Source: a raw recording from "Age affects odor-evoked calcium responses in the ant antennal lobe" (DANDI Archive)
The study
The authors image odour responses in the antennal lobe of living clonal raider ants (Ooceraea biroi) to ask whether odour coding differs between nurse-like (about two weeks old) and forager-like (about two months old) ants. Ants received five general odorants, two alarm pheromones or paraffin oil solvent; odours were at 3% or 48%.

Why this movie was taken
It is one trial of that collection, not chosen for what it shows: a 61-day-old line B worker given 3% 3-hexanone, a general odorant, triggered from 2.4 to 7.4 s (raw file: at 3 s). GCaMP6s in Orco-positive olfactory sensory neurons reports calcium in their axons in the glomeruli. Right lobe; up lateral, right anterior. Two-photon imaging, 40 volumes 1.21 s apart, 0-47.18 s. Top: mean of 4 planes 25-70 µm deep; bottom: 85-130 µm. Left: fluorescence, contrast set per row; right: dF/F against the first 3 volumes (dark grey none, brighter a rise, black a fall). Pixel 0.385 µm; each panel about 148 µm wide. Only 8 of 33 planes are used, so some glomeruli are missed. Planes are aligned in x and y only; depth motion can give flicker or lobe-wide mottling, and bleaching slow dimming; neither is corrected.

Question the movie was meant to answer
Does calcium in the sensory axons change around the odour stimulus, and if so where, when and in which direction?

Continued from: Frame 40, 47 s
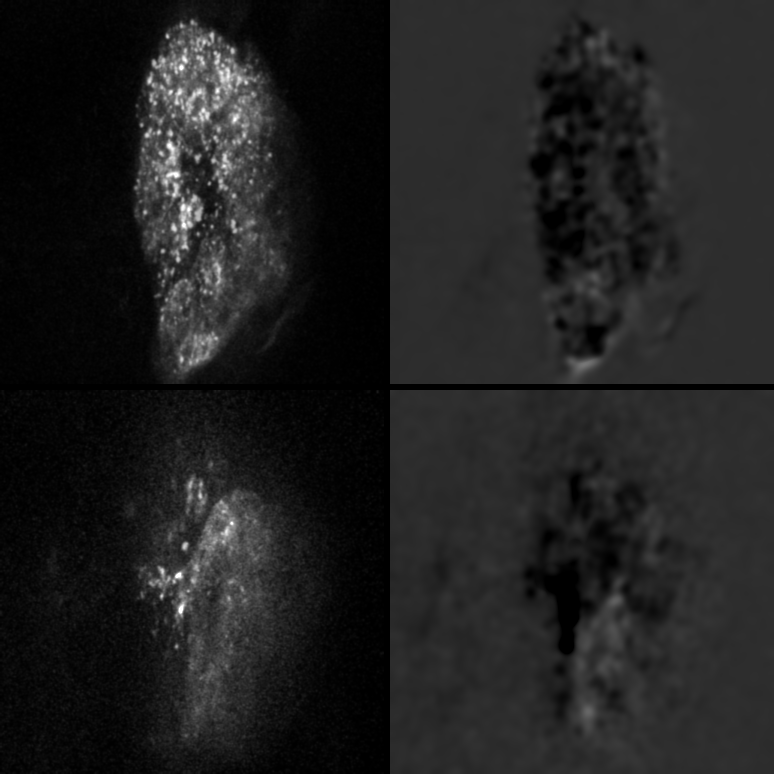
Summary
Olfactory sensory neurons carry odour information from the antenna to glomeruli in the antennal lobe, and GCaMP6s here reports calcium in their axons, the lobe's input. At rest (0 s) the dF/F was nearly flat. With 3% 3-hexanone, triggered from 2.4 to 7.4 s, one compact axon cluster about 10 by 17 µm, probably a single glomerulus, took up calcium near the anterolateral edge of the deep planes. It was about 10% above rest at 3.6 s, strong by 4.8 s, and peaked at about double its resting fluorescence at 8-10 s. The likely cause is a shared receptor driving spikes that open presynaptic calcium channels. A second, weaker patch in the medial superficial lobe rose about 45% from 6 s and is probably another responding group of axons.

Recovery was slow and stayed in place. The deep patch was at about 58% at 15 s, half its peak by about 18 s, 33% at 28 s, 23% at 34 s and only a faint trace at 47 s. Elsewhere, medial brightening and posterior darkening came and went with signs of tissue displacement, which also makes the late decay rate uncertain.

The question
Largely answered. Calcium clearly rises around the stimulus in one anterolateral deep glomerulus. Comparing 0 s with 4.8 s and 15 s shows this best, and raw fluorescence rises at the same site. Onset begins by about 3.6 s, the plateau lasts to about 10 s, and the decline takes tens of seconds (28, 34 and 47 s). The medial superficial patch rises between 4.8 and 6 s and also decays slowly. In other trials of this ant, both sites brighten again with 3-hexanone and neither shows an odour-timed rise with 3% isopropanol, so airflow alone is unlikely to explain them. A deep anterolateral patch also responds to 3-hexanone in two other ants, though whether it is the same glomerulus was not established.

The movie does not settle whether any axons are inhibited, whether still others respond weakly, or exactly when calcium returns to rest. Uncorrected depth motion and a roughly 10% loss of overall fluorescence confound these, and 25 of 33 planes are not shown. No solvent trial of this ant was compared.

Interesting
1. The glomerulus's calcium outlasts the pulse by at least 20 s, and the second 3-hexanone trial also decays slowly. Receptor neurons may keep firing, as flies' do after strong odour pulses (PMC4994068), odour may linger, or terminals may clear calcium slowly. I am fairly sure of a long tail, but not of its cause or exact length. Photoionisation measurements of the airstream, antennal recordings and shorter pulses would separate these.

2. The resting-bright neuropil just posterior to the responder shows no comparable rise. Neighbouring glomeruli may receive axons with different receptors, and the bright one may have higher resting calcium, more sensor or denser axons. The difference in response is fairly secure, its cause unknown. An odour panel at both doses, with a calcium-insensitive reference label, would test this.

3. The deep posterior puncta darken repeatedly, once before the odour, and the more medial ones stay dark from about 35 s. Displacement is most likely; presynaptic inhibition through GABA receptors, known in fly olfactory axons (PMC4994068), is a low-confidence alternative. Solvent trials of this ant, three-dimensional registration with a reference label, and then GABA receptor blockers could distinguish them.

